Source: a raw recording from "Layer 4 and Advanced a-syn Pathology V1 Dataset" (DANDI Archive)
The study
Alpha-synuclein preformed fibrils, which seed Lewy-like aggregates, were injected into mouse primary visual cortex (V1). Neuronal calcium was then imaged there in vivo, in layer 4 at 3-6 months after injection and, in another mouse line, at an advanced stage of pathology.

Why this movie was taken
It is one of many runs collected to follow activity; nobody chose it for what it shows. It is a spontaneous activity run in a live Scnn1a-Cre:GCaMP8s mouse, 3 months after injection; the file does not say whether fibrils or control were given. Two-photon imaging at 10 Hz shows GCaMP8s, mainly in layer 4 excitatory neurons; it brightens when they fire and does not label aggregates. Left: fluorescence, fixed contrast. Right: dF/F of the same field against each pixel's 30th percentile in this clip, 0% (black) to +57% (white); fine speckle is noise, embossed edges are tissue motion. The clip is 150 frames, 0.4 s apart (0-59.6 s), each averaging 4 raw frames, from raw frames 462-1061 of 3000. Frames were rigidly aligned and smoothed; bleaching was not corrected. Scale is not recorded; the picture may be rotated or mirrored.

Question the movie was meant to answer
Which cells, if any, change in calcium signal during a spontaneous run, when, and how are any changes distributed across the field?

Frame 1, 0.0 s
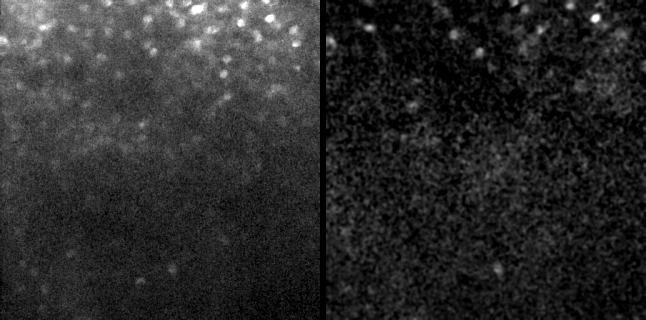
These are mainly layer 4 excitatory neurons of mouse V1, which receive visual input from the thalamus, excite one another through local recurrent synapses, pass activity to layer 2/3 and are held in check by local inhibitory cells. When such a neuron fires, calcium enters through voltage-gated channels and binds GCaMP8s; the signal rises quickly and fades over a few hundred milliseconds or longer, so each 0.4 s frame blurs single spikes into summed bursts. This run asks which cells fire without a set stimulus, and whether they do so alone or together. In other work, alpha-synuclein aggregates disturb synapses and excitability, but this animal's treatment is unknown, so nothing here can be assigned to fibrils.

Activity is currently sparse. Roughly ten somata stand above their own baseline, mostly among the densely labelled cells along one edge, with one strongest there and one lone active cell far off in the sparse, dim region. Many somata bright in raw fluorescence show little dF/F, so their brightness probably reflects indicator level or resting calcium. The dim region may have fewer labelled cells or poorer optical access, so silence there is uncertain. Faint hazy patches could be neuropil activity, barely above noise.

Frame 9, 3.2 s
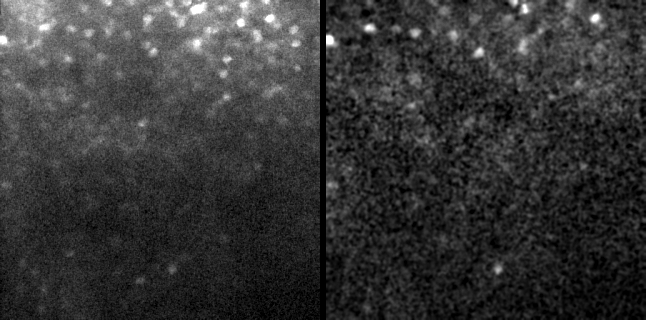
Individual layer 4 neurons are firing in their own bursts at staggered times, not as one population event. The cell at the field's margin beside the dense group climbs from weak to strong by 1.2 s and stays high, and a cell deeper in the group flares at about the same time, then fades to a hazier signal. Another soma between them builds from 2.4 s, peaks sharply at 2.8 s and eases by 3.2 s but stays well raised, so its firing has probably slowed rather than stopped. The cell strongest at the start stays near the top of the scale, dipping only slightly at 2.4-2.8 s, while two others gain at 3.2 s.

The marginal cell, like the lone distant cell, stays raised for seconds. GCaMP8s clears faster than that, so repeated firing probably keeps calcium high, though a slow focus shift could contribute. Diffuse signal strengthens at 2.0 s, dips, and returns at 3.2 s around the dense cells but hardly changes in the sparse region; shared neuropil input could do this, but so could slight axial motion.

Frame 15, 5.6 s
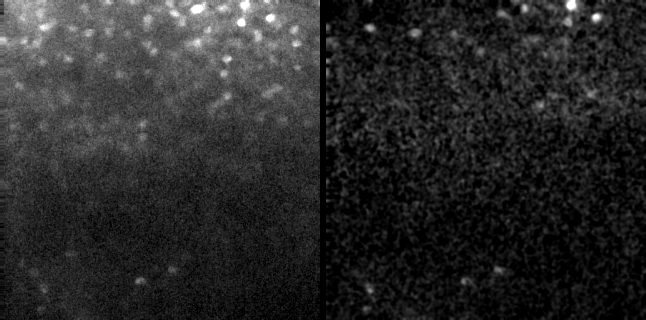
The set of active layer 4 neurons begins to change, as several dense-group cells run down together and one takes over. The soma between the margin and the centre of the dense group holds its dF/F to about 4.0 s, then declines over roughly 1.5 s, a slow fall that suggests firing tapers off rather than stopping abruptly. The marginal cell, at the top of the scale until 4.4 s, runs down over the same seconds, and so does the dense-group cell nearest it. A neighbour in the hazy part of the dense group sharpens at 4.8 s and is gone by 5.2 s, probably a brief burst. Another soma at the group's outer edge rises at 5.2 s and is among the strongest by 5.6 s, while a nearby cell stays high throughout.

In the sparse region, the lone distant cell weakens slightly as two or three others appear faintly. Diffuse background falls across much of the field, perhaps from less neuropil input. The marginal cell lies at the alignment edge, so its loss alone could be movement, but its smooth decline alongside cells farther inside makes ebbing activity likelier.

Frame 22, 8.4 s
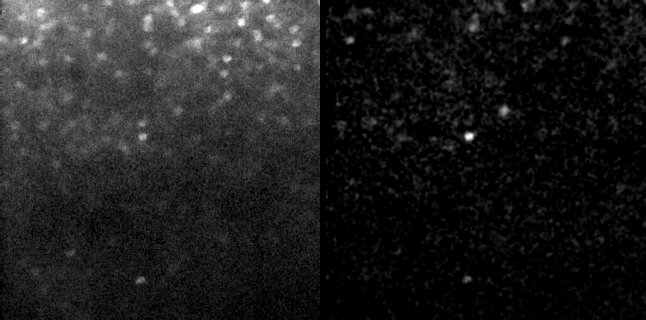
The active ensemble of layer 4 neurons turns over: within a couple of seconds of 6.0 s, about 16 of 84 measured somata rise and 16 fall, more together than independent changes would give. Dense-edge cells give way, one falling by half by 6.4 s and fading by 8.0 s, another holding strong to about 6.8 s before it fades. Both members of a close pair at the group's inner border, where labelling thins out, brighten about equally at 6.8 s. One partner drops back at 7.2 s while the other reaches the top of the dF/F scale by 7.2-7.6 s and is only slightly weaker at 8.4 s, so it probably fired a strong, sustained burst. A second soma nearby climbs to about 7.6 s and remains raised, while a hazier neighbour peaks then and fades.

The lone distant cell of the first seconds also falls to near baseline from 6.0 s. A change of cortical state or of shared input could retire one set and recruit another; a small depth step could also change many cells at once. Cells here fade over one to two seconds, as calcium signals do, and the pair's members soon diverge, which favours firing. Diffuse signal rises at 7.2-7.6 s, then drops field-wide by 8.0 s while the pair's cell stays bright.

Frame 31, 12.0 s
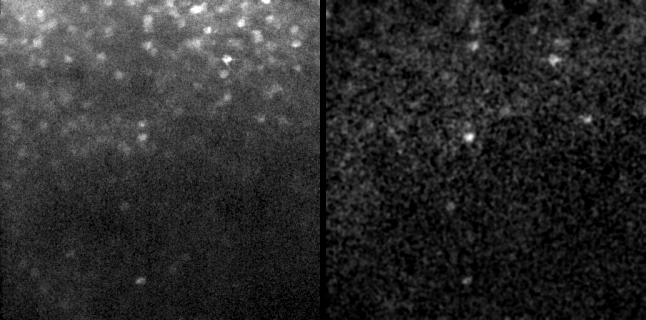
The same inner-border layer 4 neurons fire again, while new cells join at different times. The second soma, already raised, peaks at 8.8 s and then fades over about 1.5 s. The active member of the close pair stays high until about 9.6 s, drops by 10.4 s and is bright again from 11.2 to 12.0 s. Its fall and recovery suggest a pause between two bursts, with calcium cleared in between. A dense-group soma appears at 8.8 s, dips, partly recovers at 10.8 s and is gone by 11.2 s. A cell to one side of the inner border appears by 10.0 s and strengthens from 10.8 s, and two dense-group cells stand out by 12.0 s.

Diffuse signal sinks at 9.6-10.4 s, then rises across the field, even where labelling is sparse. Broad neuropil input is possible, but so is a focus or brightness change. A second distant cell, close to the lone one of the first seconds, now flickers while that first cell stays near baseline; it fades and returns largely with the background, so its change is still weak evidence of firing. The pair's active soma was only moderately raised at 10.8 s, when the background had already risen, so its later rise is probably neuronal.

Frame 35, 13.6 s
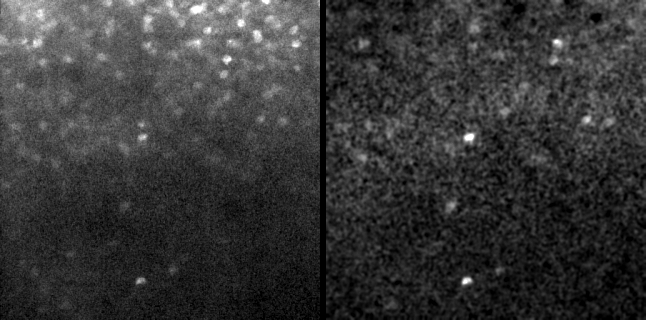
Neighbouring layer 4 neurons are changing in opposite directions, so firing is still cell-specific. In the dense group, one soma stays strong to 12.8 s and drops by 13.2 s, while the cell beside it climbs from a weaker signal at 12.4 s to overtake it. One burst probably ends as another builds; this timing alone does not show that one drives the other, and a focus shift between cells at different depths is possible. The active member of the close pair stays near the top of the scale throughout, probably by repeated firing. Beside the inner border, the cell already active dips at 12.8 s and recovers as a neighbour joins at 13.2 s.

The second distant cell strengthens by 12.4 s and stays bright at 12.8 s as diffuse signal falls, so it is now probably firing. The lone distant cell of the first seconds, close by, returns only weakly from 12.8 s. Diffuse signal surges at 13.6 s, more among the dense cells than in the sparse region; neuropil input would do this, though a brightness or focus change could contribute.

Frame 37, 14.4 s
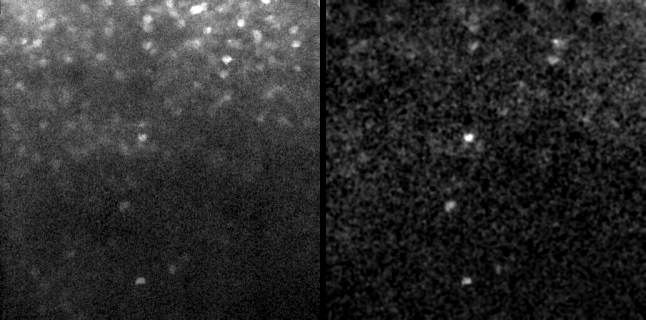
Activity narrows to a few layer 4 neurons as others fall silent. The two cells beside the inner border weaken by 14.0 s and nearly reach baseline by 14.4 s, as expected if firing stops and calcium clears from GCaMP8s within a second. In the dense group, the soma that had taken over from its neighbour holds to 14.0 s and then drops, while the adjacent cell keeps a steady, moderate signal, so the two end up closer to equal.

The active member of the close pair stays near the top of the scale. In the sparse region, the second distant cell weakens only at 14.4 s, while a cell between it and the pair strengthens to its highest so far. Both stand out although diffuse signal falls across the field, so background cannot explain them. That fall could mean less neuropil input; the pair's quiet partner dims with it in raw fluorescence, so some of these losses may be shared background rather than silenced cells.

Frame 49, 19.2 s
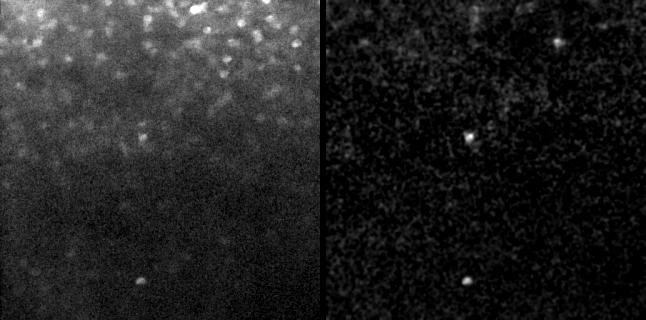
Activity is now concentrated in two widely separated layer 4 neurons, while others join only briefly. The second distant cell rebounds to the top of the scale by 15.2 s and stays strong to 18.4 s, easing only slightly by 19.2 s. The close pair's active member also stays high, dipping at 17.6-18.0 s and recovering by 18.4 s. GCaMP8s would clear within a few seconds if firing stopped, so both probably keep firing; unusually slow calcium clearance is less likely. The distant cell stays bright even when diffuse signal is low, further supporting a neuronal source.

The cell between them fades by 16.0 s and returns only faintly. In the dense group, one of two adjacent somata falls silent by 16.0 s, whereas its neighbour weakens at 15.6 s and then climbs again to a second peak at 17.6-18.8 s. Two touching somata at the far side of that group brighten at 17.6-18.4 s, and an inner-border cell flares at 16.0 and 18.4 s. All but the dense-group neighbour are faint by 19.2 s, as diffuse signal also ebbs; soma outlines stay sharp, so these brief bursts probably ended rather than slipped out of focus.

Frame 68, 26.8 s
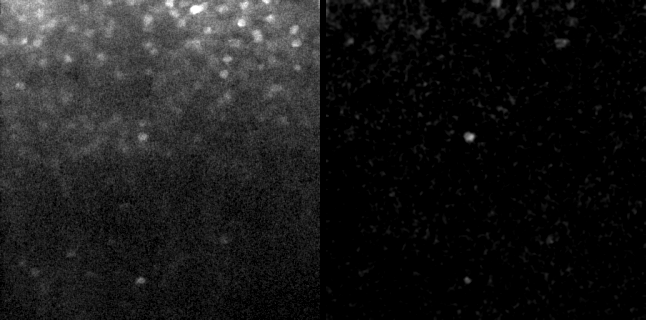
The two persistently active layer 4 neurons now fall out of step, so they are probably not locked to one shared drive. Both weaken at 20.4 s and recover strongly by 21.6 s, when the cell between them also flares. The close pair's active member then drops by 24.4 s while the second distant cell is still strong; by 26.8 s the pair's cell has recovered and the distant cell remains weak. The pair's quiet partner stays visible in raw fluorescence as its neighbour dims, so a pause in firing explains that fall better than focus loss. Their common rise could reflect brief shared input, or coincidence.

The cell between them fades by 23.2 s, consistent with a short burst. In the dense group, two neighbouring somata at one end wax and wane until 24.4 s, and a soma at the other end is lost, returns at 23.2 s and stands out at 25.6 s. Diffuse signal rises at 23.2 s, most among the dense cells, then sinks very low by 25.6 s; reduced neuropil input or a focus or brightness change could contribute.

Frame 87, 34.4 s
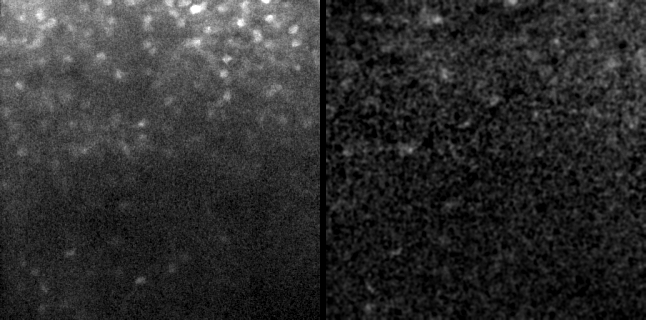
The active ensemble of layer 4 neurons turns over again: around 29 s, about 15 of 84 measured somata rise and 10 fall within a couple of seconds, more together than independent changes would give. The two persistent neurons are among those that fall. The second distant cell peaks at 28.4 s and fades by 30.4 s; the close pair's active member holds to 28.8 s, then runs down by 31.6-32.0 s. Its long-quiet partner rises abruptly at 30.0 s, stays up to 31.2 s and flares again at 32.4-32.8 s, so the pair hands over activity.

Another sparse-region neuron, silent at 28.0 s, appears at 28.8 s, reaches the top of the scale at 29.2 s, stays strong to 30.4 s and is almost gone by 32.0 s. In the dense group one soma rises at 28.8 s and stays strong past 31 s, others peak at 29.6 s, and one joins at 31.2-32.4 s. A shared input or state change could swap these sets; a small depth step is not excluded, but the persistent cells fade over two seconds or more, unlike a sudden change of plane.

At 34.4 s diffuse signal rises, mostly among the dense cells, without strong soma bursts. Soma outlines stay as sharp as before, so neuropil input is at least as likely as a focus or brightness change.

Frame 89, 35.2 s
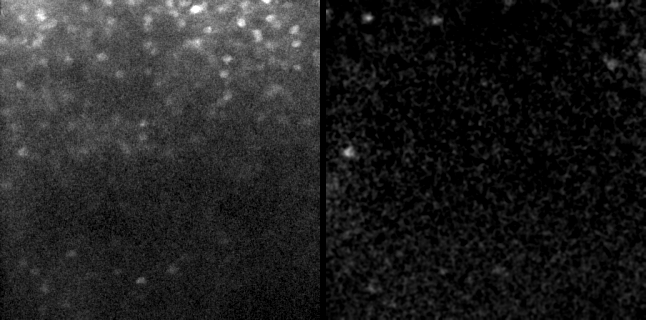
One layer 4 neuron at the side margin, where dense labelling gives way to the sparse region, begins a burst while most of the field goes quiet. Its soma is only faint at 34.4 s, stands out at 34.8 s and is the strongest by 35.2 s. It brightens in raw fluorescence too, as diffuse signal collapses, so calcium entry during firing explains it better than a general brightness change. A local depth shift could still add to it.

Two somata at the outer edge of the dense group also become distinct by 35.2 s, the weaker of them already hazily raised before. Another dense-group cell sharpens at 34.8 s and then softens, perhaps a short burst.

The diffuse signal drops mostly within the last 0.4 s, by about 6% among the dense cells but only about 1% in the sparse region, while soma outlines stay equally sharp. A loss concentrated where labelled processes are dense favours waning neuropil input over refocusing, although unlabelled background would mute any change in the dim region.

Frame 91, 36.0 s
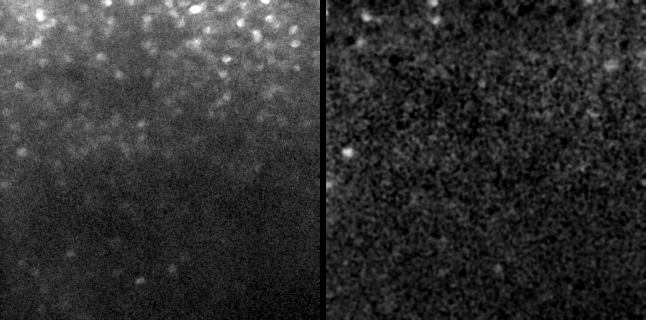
The side-margin layer 4 neuron is still active: its dF/F slackens at 35.6 s, then climbs above its earlier level by 36.0 s. A renewed burst on calcium not yet cleared fits this better than one long decay. Diffuse signal rises too, but by far less than this soma, so background cannot account for the whole gain.

In the dense group, the two outer-edge somata remain raised. A third cell near one of them emerges at 35.6 s and strengthens, while another at the very edge of the field becomes distinct beside the other by 36.0 s. These may be new bursts, though slight movement could bring either cell into view.

Diffuse signal recovers in two steps, more in the densely labelled half than in the sparse one. Neuropil input could do this: a few dense-group somata stay dark as their surroundings brighten, as silent cells would if the processes around them were active. A brightness or focus change could still contribute. The two formerly persistent neurons stay quiet.

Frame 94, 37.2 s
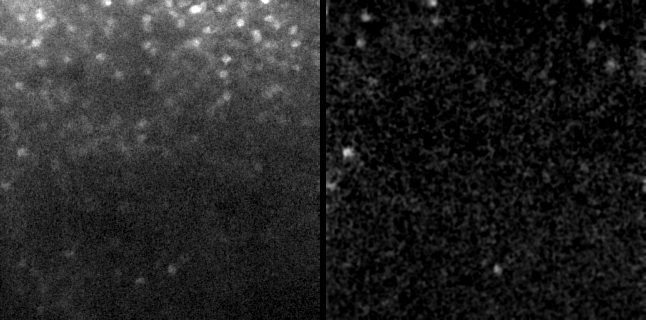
The lone distant neuron of the first seconds fires again in the sparse region while the side-margin cell keeps going, so activity is carried by a few widely separated layer 4 neurons. The sparse-region soma is faint at 36.0-36.4 s, rises at 36.8 s and remains clear at 37.2 s. It also brightens in raw fluorescence while the second distant cell close by dims, so a shared brightness change cannot explain it; a burst is likeliest, although a small depth shift could favour one cell over the other. The side-margin cell stays strong to 36.8 s and eases slightly by 37.2 s, probably held up by repeated firing.

In the dense group, the third cell noted at 36.0 s strengthens at 36.4 s and then weakens, perhaps a short burst, while one outer-edge soma fades. Diffuse signal climbs to 36.8 s among the dense cells, then falls within 0.4 s, by about 7% there and 3% in the sparse region. Ebbing neuropil input would fall most where labelled processes are dense; a focus or brightness change may add to it.

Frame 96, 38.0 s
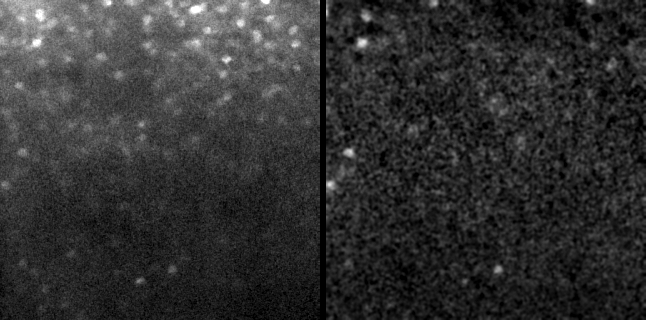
A second layer 4 neuron at the side margin joins the one already active, so two close cells now carry high calcium together. The newcomer is faint at 37.2 s, rises at 37.6 s and is bright by 38.0 s, while the first strengthens at 37.6 s and then eases. Shared input or local excitation could link them, but one staggered overlap cannot distinguish either from coincidence.

In the dense group, an outer-edge soma weakens at 37.6 s and then jumps within 0.4 s to be among the strongest, in raw fluorescence too. The soma beside it changes little, so a new burst is likeliest.

The sparse-region neuron stays raised, probably by continued firing. Its close neighbour, dim earlier, now brightens in raw fluorescence, so a depth shift may have contributed to their earlier contrast. Diffuse signal recovers field-wide in two steps; neuropil input or a focus or brightness change could explain it, and the faint hazy patches at the inner border are too weak to call firing.

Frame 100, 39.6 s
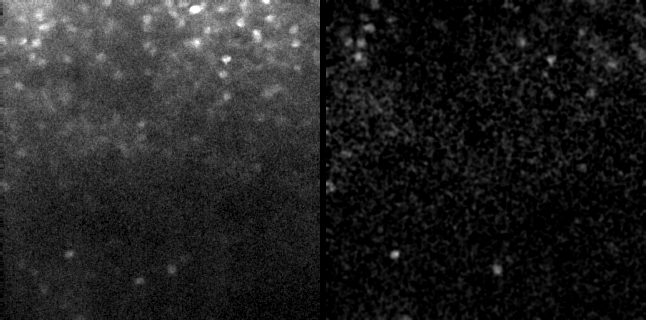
Firing returns to a layer 4 neuron in the sparse region as the two side-margin cells fall quiet. This soma, the one that burst at about 29 s, is near baseline until 38.8 s, then jumps within 0.4 s and stays bright at 39.6 s. Its rise as the surroundings dim makes a second burst likelier than a general brightness change. The lone distant neuron already active holds its signal, probably by repeated firing. Of the side-margin pair, the first weakens at 38.4 s and the second by 38.8 s; both are faint by 39.6 s. Their staggered decline suggests separate endings to firing rather than one shared shutdown.

In the dense group, the strong outer-edge soma holds to 38.8 s and then eases as a neighbour emerges at 39.2 s, with others clustered around them by 39.6 s. Several weaker somata appear elsewhere in the group. Diffuse signal falls in steps across the field. Soma outlines blur at 38.8 s and sharpen at 39.2 s, so a brief movement could make these onsets look more abrupt and reveal some of the weaker cells without new firing.

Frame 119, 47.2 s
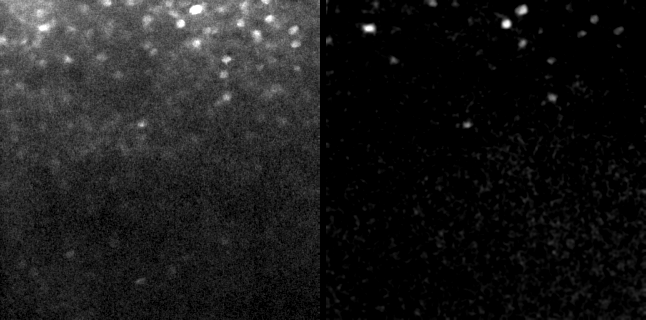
Firing returns to the dense group in a third turnover of active layer 4 neurons: around 41.6 s, about 12 of 84 measured somata rise and 14 fall together. The lone distant cell and the side-margin cell drop to baseline by 41.6-42.0 s. The other sparse-region neuron fades by 40.8 s but flares once more at 41.6 s before declining. Two dense-group somata far apart stand near the top of the dF/F scale by 42.0 s, one of them in the outer-edge cluster whose other members fade. That cell stays strong to 47.2 s, probably by repeated firing. The other weakens by 44.8 s and only partly recovers, while a neighbour climbs from faint to overtake it from 46.0 s. Shared input or a state change could start the turnover, but their different courses then need cell-specific drive; a depth step at 41.6 s is not excluded.

The close pair's other member, formerly the quiet one, flares at 42.8-43.2 s and again at 46.0 s, while the once persistent member stays silent; the side-margin soma lights at 40.8 and 46.0 s with silence between, as expected of separate bursts. By 47.2 s diffuse signal has collapsed while the active dense-group somata stay bright, so background cannot explain them.

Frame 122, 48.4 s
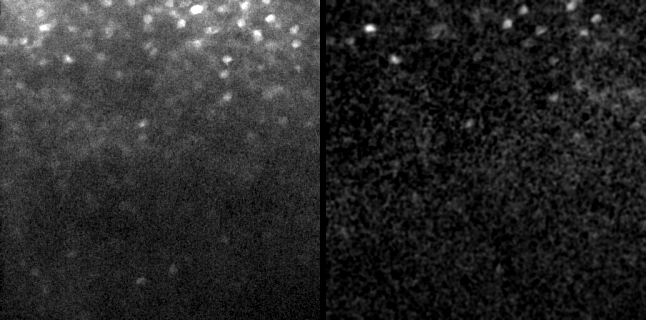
Two layer 4 neurons, the close pair's formerly quiet member and another cell toward the dense group, fire a brief burst together as the dense group's pattern shifts. Both are moderately raised at 47.2 s, peak at 47.6 s, and are fading by 48.0 s and weak by 48.4 s. Because they fall further while the surroundings brighten, calcium clearance after firing probably explains the decline, though a small depth shift could add to it. Their matching peaks could mean shared input, but one coincidence cannot show it.

In the dense group, the two neighbouring somata strong at 47.2 s weaken, one immediately and the other after 47.6 s. The far strong cell stays high, probably by repeated firing, while a soma on its inner side rises at 47.6 s and remains raised. Several outer-edge somata stand out only at 48.4 s.

Diffuse signal rises, dips in the densely labelled half at 48.0 s, then spreads field-wide, with hazy patches near one margin. Neuropil input is possible, but a focus or brightness change could also account for it and for some of the late-appearing somata.

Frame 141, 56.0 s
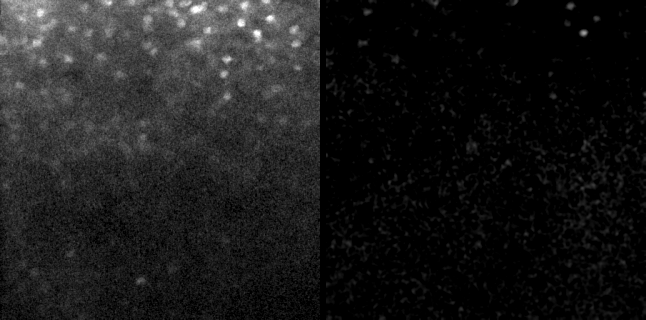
Activity moves across the dense group of layer 4 neurons and ends nearly quiet. At 49.2-49.6 s two somata stacked on the group's inner side brighten together. Only one of them took part in the 47.6 s burst; the close pair's member that fired with it then stays low. The earlier match is therefore not repeated, which weakens the case for a fixed shared input. The cell that fired twice is lost by 50.8 s while its new companion stays faintly raised, so their firing or calcium clearance differs, or depth changed.

The soma on the inner side of the far strong cell falls from 50.0 s and is weak by 51.2 s, whereas the far cell itself declines in steps from the top of the scale until about 53.6 s, as expected when repeated firing tapers off. Two neighbouring outer-edge somata stay strong to 51.6 s, then fade. By 53.2 s a different cluster has taken over, led by one soma that reaches the top of the dF/F scale, stays there to about 55.2 s and weakens by 56.0 s, probably after a sustained burst. The close pair's once persistent cell stays near baseline.

Diffuse signal swings up and down, most strongly among the dense cells, collapsing again at 56.0 s; waning neuropil input or a brightness or focus change probably deepens that final quiet.

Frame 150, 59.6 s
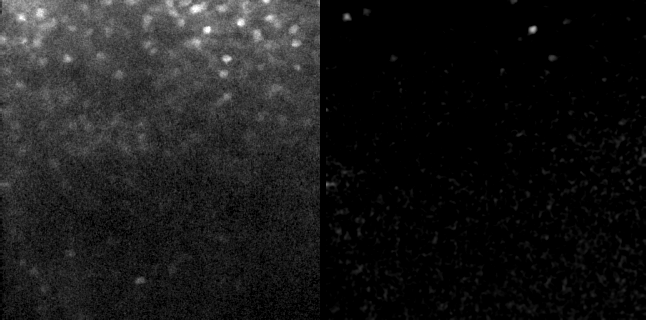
Layer 4 firing resumes in a few neurons after a near-silent moment at 56.8 s, when the previous cluster's leading soma has nearly faded to baseline. A soma at the very edge of the dense group jumps at 57.2 s and stays strong to 58.8 s. Another dense-group soma rises moderately at 57.2 s, strengthens by 58.4 s and is at the top of the scale by 58.8-59.2 s, easing by 59.6 s. It peaks as diffuse signal falls, so a sustained burst is likeliest. At the group's far end, one soma raised at 58.4 s weakens as its neighbour emerges at 59.2 s.

Two adjacent somata stacked on the dense group's inner side show a handover: one rises first at 57.2 s and declines steadily, and the other dominates by 58.4-58.8 s before fading. Both members of the close pair at the inner border stay silent meanwhile. Separate bursts in neighbours fit this best, although a depth shift could exaggerate the exchange. Diffuse signal surges at 57.2 s and collapses among the dense cells by 59.6 s, from neuropil input or a focus or brightness change.

Across the clip no moment recruits most cells at once, but the active set turned over together near 6, 29 and 41.6 s. Most active cells lie in the dense group and its inner border, with a few in the sparse region.

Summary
Layer 4 excitatory neurons receive thalamic input and excite one another; when they fire, calcium enters and GCaMP8s brightens. Over 59.6 s, small, changing sets of cells fired, and no moment recruited most of them. At three moments, near 6, 29 and 41.6 s, many cells switched on or off within a couple of seconds, splitting the clip into a few distinct activity patterns.

Until about 6 s activity lay mostly in the dense group, with one lone distant cell. From about 7 s one member of a close pair at the inner border fired strongly, joined from about 12.4 s by a second distant neuron. Both stayed mostly high, with separate dips, and ran down together at 28.4-32 s, when another sparse-region neuron and several dense-group cells lit up and the pair's other member took over.

After near-quiet around 34 s, bursts came from side-margin cells (34.8-38 s) and sparse-region cells (37-42 s, including the first lone cell again). From 41.6 s the dense group dominated, ending with one strong dense-group soma at 58.8-59.6 s. Diffuse signal swung throughout, usually more among the dense cells.

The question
The movie answers partly. Individual somata clearly change: the close-pair cell and second distant neuron, two sparse-region neurons at 39.6 s, and a dense-group soma at 59.6 s stand far above their surroundings. Active cells lie mostly in the dense group and its inner border, with a few widely scattered in the sparse region. Single bursts are mostly staggered, but the three turnovers involve about 25-32 of 84 measured somata each, more than independent timing would give.

Faint changes, diffuse swings and exact onsets remain uncertain because of motion, possible depth steps and 0.4 s averaging. Fewer active cells in the dim region may reflect labelling or optics. Nothing can be attributed to fibrils, since treatment is unknown.

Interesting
1. Two neurons kept calcium high for roughly 17 and 22 s, with partial dips. This could reflect sustained drive, raised excitability or slow calcium clearance. I am fairly sure the elevation is neuronal, but not of its cause. Deconvolving the 10 Hz traces and targeted patch recording would separate firing from clearance; treated and control mice could then be compared.

2. The turnovers may mark changes of cortical state or shared input. A sudden depth step could mimic them, but abrupt rises outnumber abrupt falls, as calcium signals do and a moving plane need not. Confidence is moderate that cells changed together, low on why. Another run from this mouse also switches abruptly; one from a second mouse drifts more smoothly. Volumetric imaging with pupil and running records would test this.

3. Neighbours often differed: the close pair flared together at 6.8 s, then one member dominated until the other took over at 30 s. Selective inputs or local inhibition could do this, as could chance. Correlations across all 3000 frames and single-cell optogenetic stimulation could test coupling.

4. Diffuse signal rose and fell widely, often without strong soma bursts (34.4 s). Neuropil activity is known to be coherent across V1 [PMC5519560], and soma outlines mostly stayed sharp, so neuropil input is plausible; brightness or focus changes are not excluded. A calcium-insensitive red marker would distinguish these.

